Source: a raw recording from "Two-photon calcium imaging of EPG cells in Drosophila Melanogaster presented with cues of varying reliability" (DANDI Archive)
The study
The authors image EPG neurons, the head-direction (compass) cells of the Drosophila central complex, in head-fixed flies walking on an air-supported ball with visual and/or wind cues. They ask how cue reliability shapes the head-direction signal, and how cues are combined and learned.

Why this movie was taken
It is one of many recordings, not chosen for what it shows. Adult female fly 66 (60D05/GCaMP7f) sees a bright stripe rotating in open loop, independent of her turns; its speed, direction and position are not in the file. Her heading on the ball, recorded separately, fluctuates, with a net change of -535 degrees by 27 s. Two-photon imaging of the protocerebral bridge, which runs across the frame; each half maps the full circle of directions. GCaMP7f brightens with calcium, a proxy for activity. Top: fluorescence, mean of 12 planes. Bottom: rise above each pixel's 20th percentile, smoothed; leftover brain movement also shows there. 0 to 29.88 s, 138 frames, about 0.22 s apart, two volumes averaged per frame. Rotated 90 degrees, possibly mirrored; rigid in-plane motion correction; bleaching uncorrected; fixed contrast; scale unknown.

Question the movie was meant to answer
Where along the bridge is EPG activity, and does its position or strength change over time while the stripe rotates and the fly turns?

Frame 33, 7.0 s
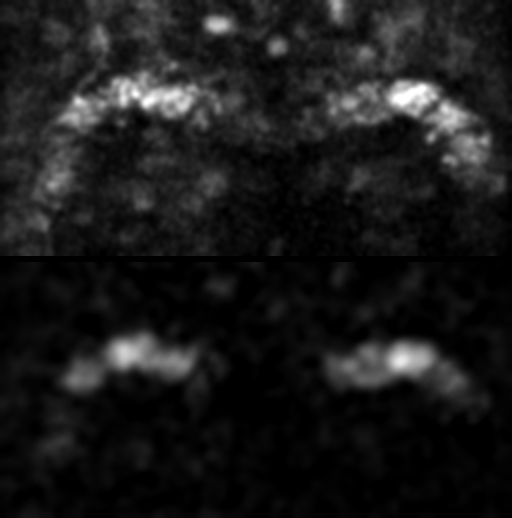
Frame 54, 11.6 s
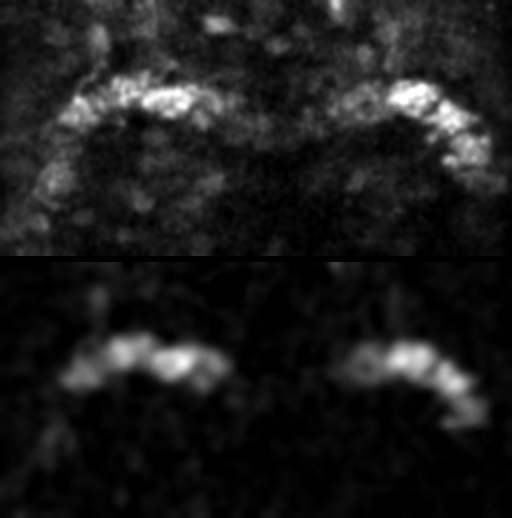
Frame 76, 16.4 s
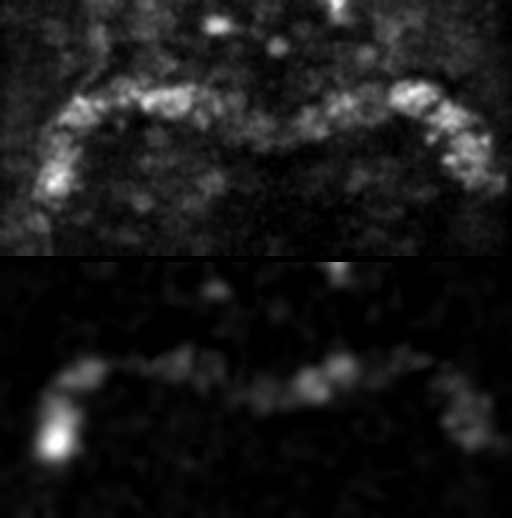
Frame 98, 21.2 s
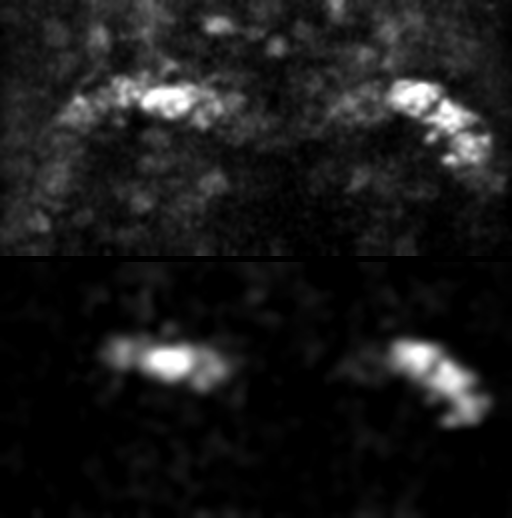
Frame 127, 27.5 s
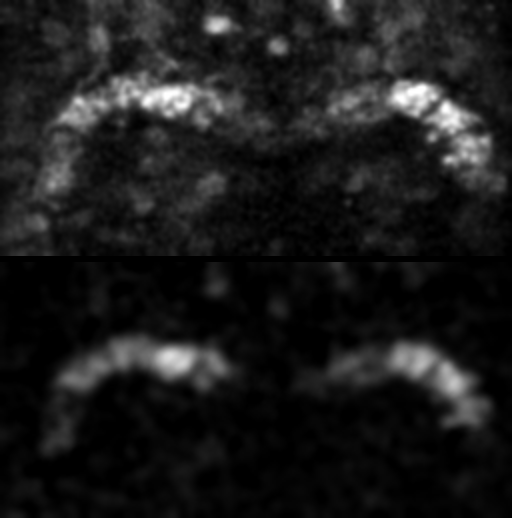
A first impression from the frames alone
The compass beat skips one cycle during the hold and then resumes in phase, as if an external clock kept running. Seen: the outer arm peaks near 7.4, 9.4, 11.1, 13.1, 15.0, 16.8 and 18.8 s. It misses a turn while the bump is held mid-arm, then peaks near 22.7, 24.4, 26.4 and 28.4 s. The gap from 18.8 to 22.7 s is about two periods of 1.9 s, so the phase survives the missed cycle. The kymograph's dark gaps show the same spacing. Inference: an internal oscillation or turning rhythm interrupted by the hold would probably restart at an arbitrary phase, whereas a stripe that kept rotating would preserve it. The bump would then have stopped following a moving stripe, and the stripe need not have paused. Two small shifts within the hold, near 19.4 and 21.2 s, are about 1.8 s apart and could be a weak remnant of the drive. This is one skipped cycle, so coincidence is possible.

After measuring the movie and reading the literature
Fly compass skips a beat, then rejoins rhythm
While a bright stripe circled a fly, the activity spot in its brain's compass usually swung round about every 1.9 seconds; it once stayed put for about three seconds and then picked the rhythm up again on time, which may mean the stripe kept circling while the compass briefly stopped following it.

The test that would settle this, the logged stripe position, cannot be run because the log is not in the file. What follows rests on one skipped cycle in one fly.

The compass of this fly beats about every 1.9 s: the bump returns to the same outer-arm glomeruli and their partners in the other half of the bridge. Its route between visits is loose and sometimes seems to reverse, and there is one off-beat peak at 8.5 s. From about 19 to 22 s the bump stays strong and sits mid-arm, and the cycle at 20.3 s almost vanishes (amplitude 1.35 against 4-10). It then rejoins the beat on time. With the period fitted only before the hold, the shift across it is -0.01 to +0.04 cycle, with a standard error of 0.05-0.07. A random restart would come this close 3-8% of the time. One skipped beat fits five times better than none or two. The observation stands; the proposed weak remnant in the hold does not.

An external clock is favoured. Source Methods describe constant rotation at speeds whose periods bracket 1.9 s, though this file cannot be tied to that experiment with certainty. Two of four other open-loop flies beat near 1.9 s, one near twice that, one drifts slowly, and the closed-loop fly has no such beat. In fly 63 the beat is already at its later phase while the ball is not turning.

Several results limit the claim. Fly 62 also loses a cycle, but its phase slides right round in the gap and its shift is too uncertain to count. Placebo gaps in this movie err by up to 0.2 cycle. This fly's heading carries its own 1.91-s rhythm, probably turning evoked by each stripe pass, and heading steps are about half as large in the hold, on four samples. Turning may therefore contribute, although bump and heading steps are uncorrelated and the heading swings are small.

The likeliest account is that the stripe kept circling and the compass let go of it for one revolution before being recaptured at the same offset. The clock's identity and the cause of the lapse are untested. Averaging and projection cannot produce it; the short excerpt only limits the count. Intermittent tracking of a fast cue is already predicted by a ring-attractor model (PMC11365315), and the source paper notes that the bump sometimes ignores a cue shift. What is left as new is a single measured example, worth checking against the stripe log over many trials.

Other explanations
1. The bump follows the fly's own stripe-driven turning, and skips when turning weakens (0.13). For: heading has an aliased rhythm with best period 1.91 s (p = 0.007); heading steps halve in the hold. Against: heading-rhythm amplitude is only 14-20 degrees; no correlation of bump and heading steps; fly 63 beats without turning. Heading is sampled at 1 Hz, below the rate needed for a 1.9-s rhythm. In this rival the stripe is still the clock.

2. Internal or turning oscillator restarted in phase by chance (0.06). For: one event, chance p = 0.03-0.08, and an inconclusive second skip. Against: similar periods across flies, absent in closed loop.

3. The stripe paused at 19-22 s (0.05). Against: the pause would have to last nearly one whole period, and Methods describe constant rotation. Not testable without the log.

4. Image artefact (below 0.01). Averaging two volumes (0.22 s) and 12 planes cannot create or remove a 1.9-s cycle in paired glomeruli; the analysis used the raw-fluorescence panel, so the percentile baseline of the bottom panel plays no part. The excerpt is short, which limits it to one skip.

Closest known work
Nearest opened: PMC11365315, a ring-attractor model given a fast external cue and a self-motion signal; above a speed limit it switches between tracking the cue and the self-motion signal and may realign after several cycles. Same: intermittent tracking with the cue still moving. Differs: simulation on a scale of hundreds of milliseconds. Left as new: one measured single-revolution skip with phase kept, in one fly.

PMC12321575 (opened, source paper): the bump sometimes ignores a shifted cue; open-loop rotation was used. Differs: no per-cycle phase analysis in the passages read.

PMC5440168 (opened): P-EN velocity input; closed loop and darkness in the passages read.

PMC12724720 (opened): cue tethering in closed loop and its loss in darkness; no open-loop skip in the passages read.

PMC10060160 and PMC5306390: abstracts only. PMC4704792, PMC7753972 and PMC7115876 could not be opened, so older fly experiments on compass tracking were not checked and the novelty call is provisional.

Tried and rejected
Weak in-phase remnant in the hold: phase 0.26 off at amplitude 1.35. Zero or two skipped cycles: rms fivefold larger. Period fit within the hold alone: no 1.9-s peak. Fly 62 as a confirming skip, which I first counted: withdrawn, because the shift has SE 0.13-0.31 and its phase runs through a full cycle in the gap. It also has other weak cycles (amplitude 2.43 at 5.0 s with phase +0.12; 2.22 at 27.7 s). Joint-period shifts near zero in a check were not used, since fitting across the gap forces them. Unwrapped bump angle: direction ambiguous, frequent reversals. Bump angle minus the clock: only moderate concentration (0.43), so following is loose even outside the hold. Travelling-versus-standing index: uninformative. Heading rhythm near 2 s: present in flies 66 and 30, not in 62, 63 or 64.

